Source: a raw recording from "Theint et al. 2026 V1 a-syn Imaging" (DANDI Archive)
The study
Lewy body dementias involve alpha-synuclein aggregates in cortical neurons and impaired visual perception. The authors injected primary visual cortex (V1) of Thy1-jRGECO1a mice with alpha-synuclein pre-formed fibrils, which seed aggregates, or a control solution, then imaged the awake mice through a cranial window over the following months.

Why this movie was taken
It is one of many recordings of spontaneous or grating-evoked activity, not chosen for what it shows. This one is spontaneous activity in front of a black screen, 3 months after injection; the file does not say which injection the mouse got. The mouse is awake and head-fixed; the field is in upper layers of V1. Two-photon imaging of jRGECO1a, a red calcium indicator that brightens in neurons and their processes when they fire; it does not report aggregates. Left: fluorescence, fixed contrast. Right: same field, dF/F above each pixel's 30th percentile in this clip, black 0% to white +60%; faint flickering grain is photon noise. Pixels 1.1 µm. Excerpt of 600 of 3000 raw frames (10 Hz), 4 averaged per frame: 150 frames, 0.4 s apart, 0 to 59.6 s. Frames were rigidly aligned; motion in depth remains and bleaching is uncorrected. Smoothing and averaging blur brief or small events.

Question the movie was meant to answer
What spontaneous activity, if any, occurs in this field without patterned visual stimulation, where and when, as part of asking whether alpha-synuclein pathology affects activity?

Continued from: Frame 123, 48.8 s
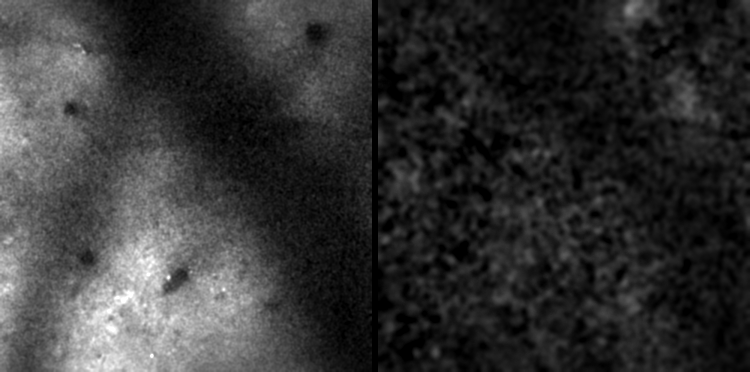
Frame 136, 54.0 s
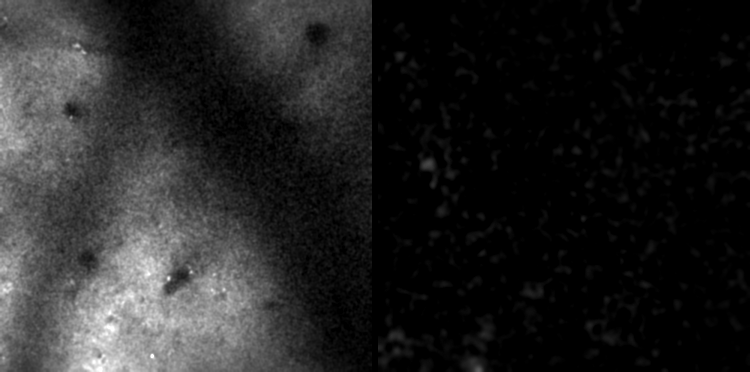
The three-cornered structure in the lower-left wedge fires again. It is at 24% at 49.6 s while the neuropil is near baseline, peaks near 38% at 50.0 s, stays above 30% through 50.8 s and returns to its surroundings by 51.2 s. A plateau of about 1 s followed by a fast fall fits repeated spiking that stops. A second structure higher in the wedge brightens to about 36% at 50.4 s and holds 27% at 50.8 s, so it too probably fires as the neuropil lifts. The elongated structure beside the three-cornered one brightens from 52.0 to 52.8 s, peaking near 29% at 52.4 s.

The neuropil rises by 8 to 10% across the left and wedge at 50.4 s, weakens over about 1.2 s, and rises again by 7 to 8% at 52.4 s. Coming with local firing, these lifts are plausible signs of weak shared input. By 54.0 s fluorescence is 3 to 6% below baseline almost everywhere, including beneath the shadow, without any change in vessel outlines; less input or less collected light could explain it.

A left-hand spot peaks at 53.6 s, before the dip, and is fading at 54.0 s, as a transient would; one at the wedge's bottom is just appearing. The patches beyond the shadow fade, and the top one returns weakly at 51.2 s.

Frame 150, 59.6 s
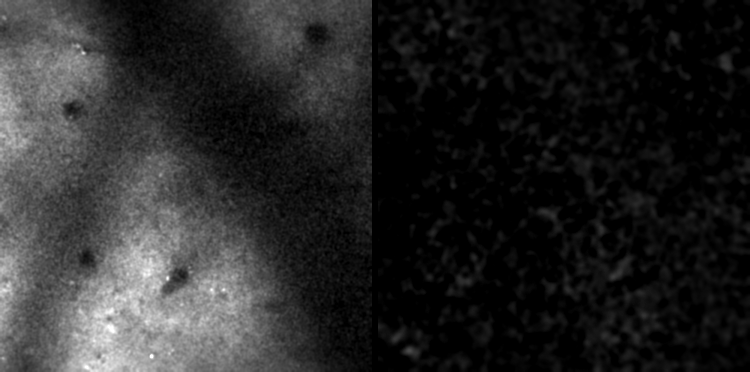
A last cluster of small local signals gives way to neuropil that stays within a few percent of baseline. The structure at the bottom of the wedge climbs to about 35% at 54.8 s and decays to 12% at 55.2 s; the elongated structure in the lower-left wedge holds 20% from 54.4 to 54.8 s and fades; a left-edge structure peaks near 24% at 55.2 s. A further structure low on the left stays at about 20 to 30% from 55.2 to 56.4 s, and one at the wedge's bottom flares at 55.6 s and is half as bright at 56.0 s. Their peaks are staggered over 2 s and they decay in place, so sparse firing is the simplest reading. Several spots sharpen together at 54.4 s, however, and a small displacement may contribute at that moment. The three-cornered structure that was so active from 22.8 to 50.8 s is silent throughout.

From 56.8 s the neuropil drifts weakly, lifts by about 3 to 4% in the wedge at 59.2 s and is back slightly below baseline at 59.6 s. Weak shared input is possible. The clip therefore supports sparse, recurring local transients and modest shared fluctuation, with no unambiguous circuit-wide burst, and cannot tie this pattern to alpha-synuclein.

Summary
Excitatory neurons in upper V1 carry jRGECO1a, which brightens when calcium enters during spiking or strong local dendritic input and, in Thy1 lines, halves within 110 to 180 ms [PMC6181368]. With no patterned stimulus, recurrent circuits, thalamic input and arousal should drive most firing. Here small structures, probably somata or dendrite segments, brighten and decay in place one or a few at a time. The most active is a three-cornered structure in the lower-left wedge: mostly quiet at first, it fires in bouts peaking near 23, 27, 31 to 34, 38, 42 and 50 s, twice reaching +60%. Others fire at the wedge's top (12, 18, 24 s), lower left (16 s), bottom left (30.8, 34.4, 38.0 s) and bottom (40.4, 42.0, 45.2 s). A dendrite-like process fires at the top of the field at 36 s. The neuropil fluctuates by up to about 10%, with lifts near 9, 16, 19, 35, 37, 41, 50 and 52 s and dips near 0.4, 13, 28, 29, 36, 41, 46 and 54 s. The neuropil ends near baseline.

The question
Partly answered. The field shows sparse, recurring, local calcium transients, mainly in the wedge and along the left edge, plus weak field-wide fluctuation, with no unambiguous circuit-wide burst. The transient at 24.0 s, decaying over 1.2 s, and the firing at 27.2 and 38.0 s, confined to single structures amid fixed vessels and puncta, support real firing most strongly. The field-wide dips are brief, and vessel outlines stay fixed through most of them, so they show neither silencing nor clear displacement; small movements are likeliest around 16 to 18, 35.6 to 36.4 and 54.4 s. Vessel shadows hide part of the field, and few identifiable somata lie in this plane, so quiet here does not mean quiet cortex. Without treatment identity or controls, the clip cannot say whether alpha-synuclein alters activity.

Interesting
1. A few sites fire repeatedly while most structures stay quiet, and several peak together near 38, 40.4 and 42 s. A few cells or branches may dominate spontaneous firing, partly through shared input. Confidence is moderate. Fast volumetric imaging with a calcium-insensitive reference fluorophore would separate cells from branches and exclude residual depth motion.

2. Whole-field fluorescence varies by about 3% (standard deviation) between moments, and by 3.6 to 4.5% in three other spontaneous recordings, one from another mouse, so it is not peculiar to this field. Shared neuropil input, changes in collected light and small depth shifts could all contribute; some dips spare the vessel shadow and others do not, so more than one cause is likely. Confidence is low for any single cause. Locomotion and pupil recordings, a laser power monitor and a reference z-stack would test this.

3. The main vessel shadow lightens and narrows for about 1 to 2 s near 7, 17 and 36 s. The surface vessel may be constricting, or the brain may be shifting beneath it. Confidence is low. Labelled plasma and vessel-diameter scans would tell.

4. Bright puncta beside the central vessel persist in raw fluorescence without sustained dF/F signals. They could be non-responsive indicator in lysosomes, as reported for jRGECO1a [PMC4846379], or autofluorescent lipofuscin in perivascular macrophages; bright processes in cross-section are also possible. Confidence is low. Spectral imaging, then LAMP1 and CD206 staining, would distinguish these; phospho-synuclein staining could test any link to aggregates.

